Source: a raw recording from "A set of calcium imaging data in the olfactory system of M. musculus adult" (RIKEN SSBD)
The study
The authors use in vivo two-photon GCaMP imaging at several stages of the mouse olfactory system (sensory neuron cell bodies, their axon terminals in glomeruli, mitral/tufted cells) and compare activity under different nasal airflow and odor conditions.

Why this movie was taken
It is one trial of a series combining two odors (guaiacol 1:1000, acetophenone 1:100) with periodic or continuous airflow. This one is labelled acetophenone 1:100 with periodic airflow, one artificial sniff per 0.6 s (inferred from labels and the series' signals). The site is olfactory bulb mitral/tufted cells, inferred to be dendrites in glomeruli; the GCaMP variant is not recorded. Both panels show the same 509 x 24 µm strip, 0.66 µm per pixel. Top: fluorescence in gray. Bottom: dF/F against the 47-52 s mean (black no change, red +30%, yellow +80%, white +150% or more, blue -25%, cyan -50%), blurred by 4 µm, detector offset not subtracted. Frames are 0.106 s apart, each the mean of 3 scans, covering 47.0-68.8 s of a 76 s recording. No motion or bleaching correction. Stimulus times are not recorded; odor onset near 54 s is inferred from sampled trials.

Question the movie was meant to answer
Does mitral/tufted signal change during acetophenone under periodic airflow, where along the strip, in which direction, and with what relation to the sniff cycle?

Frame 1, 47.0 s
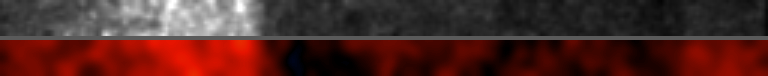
Mitral and tufted cells are the output neurons of the olfactory bulb. Each sends an apical dendrite into one glomerulus, where its tuft receives glutamate from sensory axons that share one odorant receptor, while periglomerular and other local interneurons shape or suppress that drive. GCaMP reports the calcium that enters as these cells depolarise and fire, more slowly than the spikes themselves. Other work shows that many olfactory sensory neurons also respond to airflow pressure, so artificial sniffs can drive the bulb without odor. The trial asks whether acetophenone adds to, suppresses or re-times that rhythm, glomerulus by glomerulus.

Odor is probably still absent, yet one group of dendrites is already above its own pre-odor average. GCaMP is strongest in a densely labelled stretch that ends abruptly about 170 µm along the strip, probably a glomerular border, and there it sits roughly 20-35% above the 47-52 s mean. Beyond that border the neuropil is dim and mostly near baseline. The first 60 µm and the far end are about 15% up; the unsubtracted detector offset would shrink fractional changes where labelling is dim. The active tufts may be near the peak of a sniff-driven calcium transient, but spontaneous bursting would look the same in one frame, so following cycles must show whether it repeats every 0.6 s.

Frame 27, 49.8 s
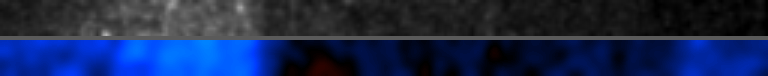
The mitral/tufted tufts in the densely labelled glomerulus are rising and falling in calcium with every artificial sniff before odor, so the elevation at 47.0 s was one phase of a rhythm, not a sustained state. GCaMP there peaks about 31-33% above the mean at 47.5, 48.2, 48.7 and 49.3 s and falls to about 29-33% below it in between and again at 49.8 s. The low phase need not mean inhibition: the mean includes the peaks, so troughs between transients fall below it.

The period is 0.60 s, which favors airflow-driven sensory input over spontaneous bursting. A trial at the same site with continuous airflow supports this, because the dense glomerulus there shows almost no 0.6 s rhythm (about 1% against 31%). Calcium rises within about 0.2 s and clears over the next 0.3-0.4 s, fast enough to follow individual sniffs.

The strong swings stop sharply at the glomerular border. The first 60 µm swing by about 17% and the far end by about 13%, both within 0.05 s of the dense glomerulus. Fine structure stays in place and the middle neuropil changes little, making tissue movement an unlikely main cause.

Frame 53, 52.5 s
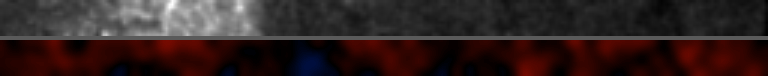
The mitral/tufted tufts are still following each artificial sniff before the inferred odor onset, with steady strength and timing. In the densely labelled glomerulus, five further transients peak about 26-32% above the mean, near 50.0, 50.5, 51.1, 51.8 and 52.3 s, and the troughs between them lie about 29-34% below it. No slower rhythm lies under the sniff cycle.

Each transient rises within about 0.2 s and declines over the next 0.3-0.4 s. That shape suits a brief synchronous sensory volley followed by calcium clearance.

The strong swing still ends at the glomerular border. The first 60 µm and the far end follow at roughly half the strength or less, and the tufts just past the border (about 190-225 µm) barely move, so the drive remains glomerulus-selective. Peaks and troughs match earlier ones, giving a stable pre-odor reference.

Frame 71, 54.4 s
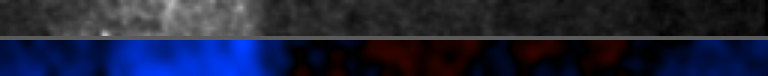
Air-driven input is still pacing the mitral/tufted tufts, and no acetophenone effect has appeared yet. In the densely labelled glomerulus, GCaMP peaks at +30-35% near 52.9, 53.6 and 54.1 s, with troughs of -28 to -33% between, and it is falling again at 54.4 s. Amplitude and period match the preceding 5 s, so the airflow drive is neither growing nor fading.

The fainter tufts follow the same sniff with their own delays. The first 60 µm lag the dense glomerulus by about 0.03 s and the far end by 0.05 s, while tufts at about 345-430 µm, swinging only 7%, lag by 0.1 s. They are therefore slightly high at 53.1 s, when the dense glomerulus has already dropped. Scattered light from the dense glomerulus would not be delayed, so this lag is probably neural: later sensory input or local inhibition could produce it. The 240-340 µm tufts show only a small extra rise, to about +12%, near 53.0 s, which the next sniffs do not repeat.

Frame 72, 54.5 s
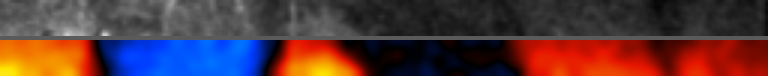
Acetophenone has probably now reached the epithelium, recruiting mitral/tufted tufts that airflow alone moved much less. Within one 0.1 s step, GCaMP jumps to about 40-85% above the mean in the first 60 µm, to about 45-50% on average in a patch just past the dense glomerulus (about 185-240 µm), to about 30% at 345-425 µm and to about 20% toward the far end, with a weaker gap near 440 µm. Such a fast, simultaneous onset in separated patches suggests synchronous volleys from several odorant-receptor channels, with local excitation probably amplifying them.

Tufts in the dense glomerulus are about 30% below the mean, a depth matching earlier sniff troughs, so odor-evoked inhibition is not yet shown. The middle neuropil at 240-340 µm has not responded. This patchwork, with fine structure in place, argues against tissue movement.

The new response appears in the dense glomerulus's trough, about 0.1 s before the first 60 µm would normally begin their airflow rise. It therefore probably belongs to the start of the new sniff and runs ahead of the airflow response. The first 60 µm now looks like a separate glomerulus.

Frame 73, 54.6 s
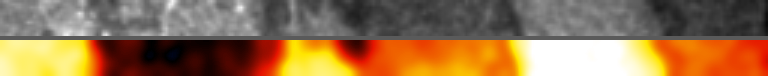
Acetophenone-driven excitation is building across most of the strip, and glomeruli differ in gain and latency. Mitral/tufted tufts at about 345-425 µm jump from roughly 30% above the mean to at least 150%, the display ceiling. Their abrupt borders mark them as one glomerulus, probably receiving strongly tuned sensory input amplified by local excitation. The first 60 µm reach about 110% and the patch past the dense glomerulus about 85%, while the far end gains less, reaching about 45%.

The middle neuropil was late rather than spared: it rises from baseline to about 50%. Weaker or slower receptor drive could explain this. Scattered light may contribute, but a notch near 235-240 µm stays at about half that level.

The dense glomerulus recovers from about 30% below the mean to near baseline. Its next airflow peak is due around 54.7 s, so this needs no odor drive. The odor response therefore leads the airflow response within the same sniff.

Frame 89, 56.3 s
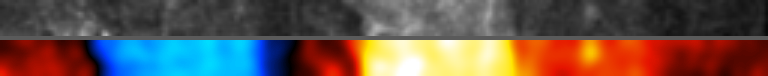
Acetophenone now splits the glomeruli into sustained, fading and suppressed outputs. Mitral/tufted tufts at 240-340 µm pass the display ceiling by 54.7-54.9 s and become the strongest responders, so late recruitment fits better than weak drive. Each sniff still moves their calcium steeply, from troughs of about +110-130% at 55.2 and 55.8 s to peaks estimated at +220-245%. Probably each sniff renews sensory input before the previous transient clears.

The 345-425 µm glomerulus falls from about +145% at 56.0 s to +40% at 56.3 s. In the first odor sniff the first 60 µm peak at 54.6 s, the 345-425 µm tufts at 54.7 s and the middle at 54.9 s. The 185-240 µm patch peaks near +85% on two sniffs and then fades, as does the far end, both to about +10-15%, perhaps through receptor adaptation or growing inhibition.

The dense glomerulus is suppressed from the first odor sniff: that peak reaches only about +9% instead of +30%, and the next two reach -11% and -5%. Its troughs also deepen, from about -31% to -44%. Acetophenone thus mainly removes the peaks but lowers the floor too. Interneuron-mediated lateral inhibition is plausible, but reduced receptor drive could do the same.

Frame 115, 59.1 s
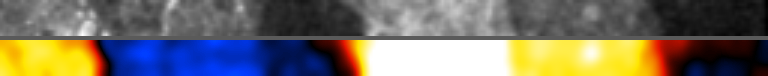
Acetophenone has settled the mitral/tufted tufts into a regular pattern in which each sniff renews sensory input and glomeruli differ in strength, timing and adaptation. The first 60 µm peak at about +127-137% on every sniff, with no decline. The 345-425 µm glomerulus slips from peaks of about +150% to +122%, and the middle tufts from about +208% to +189%, so these outputs adapt slowly. The middle tufts peak about 0.13 s after the first 60 µm and clear less between sniffs, holding above about +115%. A soma-sized structure, about 9 µm across near 390 µm, keeps more calcium between sniffs than the tufts around it.

The dense glomerulus still follows airflow, from about -5% at its peaks to -44% at its troughs. Odor shrinks its peaks and lowers its troughs but keeps their timing, fitting reduced drive or lateral inhibition.

The 185-240 µm patch slips slightly below baseline and almost loses its sniff rhythm. The far end keeps a small ripple, shrinking from about +16% to +5% at its peaks, that comes roughly 0.2 s after the first 60 µm peak. Since odor drive persists elsewhere, this fading is glomerulus-specific, through receptor adaptation or local inhibition.

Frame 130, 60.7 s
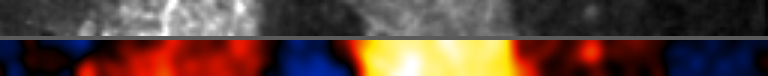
Acetophenone drive has probably ended between the sniffs at 60.1 and 60.7 s, while airflow continues. Through 60.1 s each sniff still renewed the odor response, taking the mitral/tufted tufts of the first 60 µm and the 345-425 µm glomerulus from roughly +20-30% at 59.9 s to about +115-125%. One sniff later, at matching phase, they are near baseline and about +10%. The dense glomerulus rises to about +22% at that same moment, so a missed sniff is unlikely.

Release of the dense glomerulus comes mainly with this first odorless sniff. Its earlier peaks crept only from about -6% to zero over the last three odor sniffs and its last trough eased from -44% to -38%, while its neighbours stayed strongly excited. Suppression therefore lasted about as long as the neighbours' excitation. Release from lateral inhibition or recovery of reduced receptor drive could both explain this.

The middle tufts remain near +115%, their earlier trough level, where another peak was due. They have lost the renewed input that produced their peaks, but slower clearance or persistent firing keeps calcium high. The 185-240 µm patch stays slightly below baseline.

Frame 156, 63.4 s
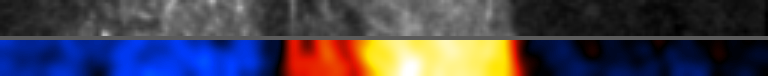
With acetophenone drive gone, the mitral/tufted outputs take different paths. Tufts at 240-340 µm hold about +100-130% for 2.7 s, so slow clearance no longer suffices: calcium in neighbouring glomeruli falls within a sniff. A small sniff ripple of about ±10% continues, but its peaks now come about 0.4 s after those of the dense glomerulus, against 0.12 s during odor. Persistent depolarisation or lasting sensory input would explain the plateau better; in other work some glomeruli show glutamate release that declines slowly after odor ends [PMC8059884].

The dense glomerulus swings fully again, from -29% to peaks of +28-38%, the largest at 61.3 s slightly above its pre-odor level, suggesting a weak rebound from suppression. The first 60 µm instead drop to about -20 to -25% and hardly follow the sniff until 62.4 s. Airflow peaks then return, reaching -6% at 62.6 s and +8% at 63.2 s, so after-inhibition or receptor adaptation lifts within about 1.5-2 s.

A soma-sized structure near 390 µm fades over about 2 s, slower than the tufts around it. The 185-240 µm patch, below baseline until about 62.2 s, rises to +14% at 62.9 s and about +31% by 63.4 s while the dense glomerulus falls. This delayed off-response may be release from inhibition or recruitment by persistent local excitation.

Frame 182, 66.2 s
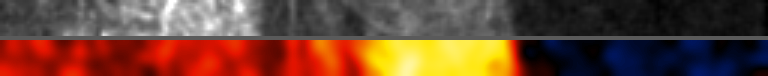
The mitral/tufted tufts at 185-240 µm have turned their off-response into a growing, sniff-paced output. GCaMP peaks there climb sniff by sniff, from about +31% at 63.4 s through +41%, +60% and +74% to +83% at 65.8 s, and the troughs climb too, from about +8% to +35%. The transient comes about 0.29 s after that of the dense glomerulus, half a sniff, so one is high when the other is low. Slower sensory input could cause this lag, for example from retained odorant reaching receptors recovering from adaptation; so could excitation arriving after a brief inhibition.

The middle tufts hold about +80-125%. Their ripple has grown to about ±16% and still peaks nearly 0.4 s after the dense glomerulus. Sniffs therefore modulate this plateau increasingly, so purely self-sustained firing is less likely.

The first 60 µm regain their sniff rhythm and strengthen, with peaks rising from about +16% at 63.8 s to +28% at 65.5 s, above their pre-odor +17%. Suppression there has lifted into a modest rebound. The dense glomerulus repeats its pre-odor swing, and the 345-425 µm glomerulus stays near or slightly below baseline, making aftereffects glomerulus-specific.

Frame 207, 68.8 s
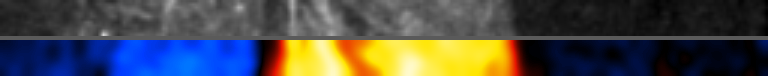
The mitral/tufted outputs have nearly settled into a post-odor state, with airflow driving some glomeruli while two neighbours stay excited about 8 s after acetophenone drive ended. The dense glomerulus repeats peaks of about +24-31% and troughs of -29 to -35%, close to its pre-odor cycle. The first 60 µm now peak as high, at about +27-30%, against +17% before odor, though their troughs are shallower, so airflow still drives them more strongly than at the start.

The 185-240 µm tufts cycle half a sniff later, from about +40-45% to +93-102%, and their growth has nearly stopped. The middle tufts decline slowly, now moving between about +73% and +119% with a clear sniff ripple. A thin, dimmer border between them stays near +40-50%, supporting two separate glomeruli. Input from retained odorant, renewed by each sniff and amplified locally, could sustain both. In a continuous-airflow trial at the same site the middle plateau also persists but the delayed 185-240 µm response does not appear, so pulsed sniffs are probably needed only for the latter. Persistent firing may contribute, and these trials cannot exclude it. The 345-425 µm glomerulus stays near or below baseline, so strong odor drive alone does not predict an aftereffect.

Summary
Mitral and tufted cells relay each glomerulus's sensory input to the brain, shaped by local interneurons. Before odor (47.0-54.4 s), the tufts of the dense glomerulus (about 70-170 µm) rose and fell by about 30% with every 0.60 s artificial sniff, probably through airflow-sensitive receptor neurons. The first 60 µm and the far end followed at 13-17% and other tufts barely moved. With continuous airflow at the same site this rhythm is almost absent.

From 54.5 s acetophenone recruited several other glomeruli within about 0.1-0.4 s. The first 60 µm and the 345-425 µm glomerulus fired renewed transients with each sniff. The 240-340 µm tufts joined later, swinging between about +110% and +245% at first, while the 185-240 µm patch and the far end responded and then faded. The dense glomerulus lost its peaks and its troughs deepened.

Renewed odor drive ended between the sniffs at 60.1 and 60.7 s, and the dense glomerulus recovered with the first odorless sniff. The first 60 µm stayed about 20% below baseline until 62.4 s, then followed airflow more strongly than before odor. The 240-340 µm tufts held a slowly declining plateau, and the 185-240 µm tufts developed a delayed, sniff-paced response from about 62.5-63 s. Both were still active at 68.8 s.

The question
Largely answered. Signal clearly changes during acetophenone: it rises in the first 60 µm, at 240-340 µm and at 345-425 µm, and rises transiently at 185-240 µm and the far end (54.5-56.3 s). Peaks in the first 60 µm hold near +130%, while those at 345-425 µm slip from about +170% to +116%. In the dense glomerulus, peaks fall from about +31% to -5% and troughs from -31% to -44%. With continuous airflow, where there are no peaks to lose, it still falls by about 15% on average, so odor lowers its level and does not only flatten the rhythm. Whether this is synaptic inhibition or reduced sensory drive is not shown.

Most responses follow the sniff. During odor the dense glomerulus and the first 60 µm peak together, within 0.02 s; the 345-425 µm tufts peak about 0.03 s later, the middle about 0.12 s and the far end about 0.2 s. The odor peaks at 345-425 µm come roughly 0.08 s earlier, and those of the first 60 µm about 0.05 s earlier, than their own airflow peaks. A second acetophenone trial repeats the pattern and nearly the same lags. Phase relative to the sniff itself stays unknown, because sniff times are not recorded, and the unsubtracted offset makes amplitudes hard to compare between glomeruli.

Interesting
1. Output outlasts odor drive by about 8 s in two neighboring glomeruli, one as a plateau and one as a delayed response that grows over about ten sniffs. Both repeat in a second trial. With continuous airflow the plateau persists but the delayed response is missing, so the latter probably needs sniff pulses. Retained odorant and persistent local excitation both fit; in other work some glomeruli show slowly declining glutamate after odor [PMC8059884], while tufted cells can evoke mitral cell bursts of about 1.5 s [PMC12044044]. Stopping airflow after odor, or imaging sensory terminals in the same glomeruli, would help separate them.

2. The airflow-driven glomerulus is suppressed from the first odor sniff and released with the first sniff without odor, with a slight rebound. Odor may mute airflow signals through lateral inhibition or reduced receptor drive. Other work found mitral/tufted suppression nearly always accompanied by less glutamate input [PMC8059884] and strong lateral inhibition to be scarce [PMC6367436], so reduced drive deserves weight. I am confident of the suppression, not of its cause. Imaging receptor axons, then blocking GABA receptors locally, would test this.

3. Neighboring glomeruli peak at different sniff phases, and phase changes with odor state. The 240-340 µm tufts move from about 0.12 s to 0.4 s after the dense glomerulus once odor ends, and the 185-240 µm tufts settle half a sniff from it. Timing could carry odor information. I am confident of the lags. Repeating the trial at several sniff periods would show whether the lag is a fixed delay or a fixed phase.

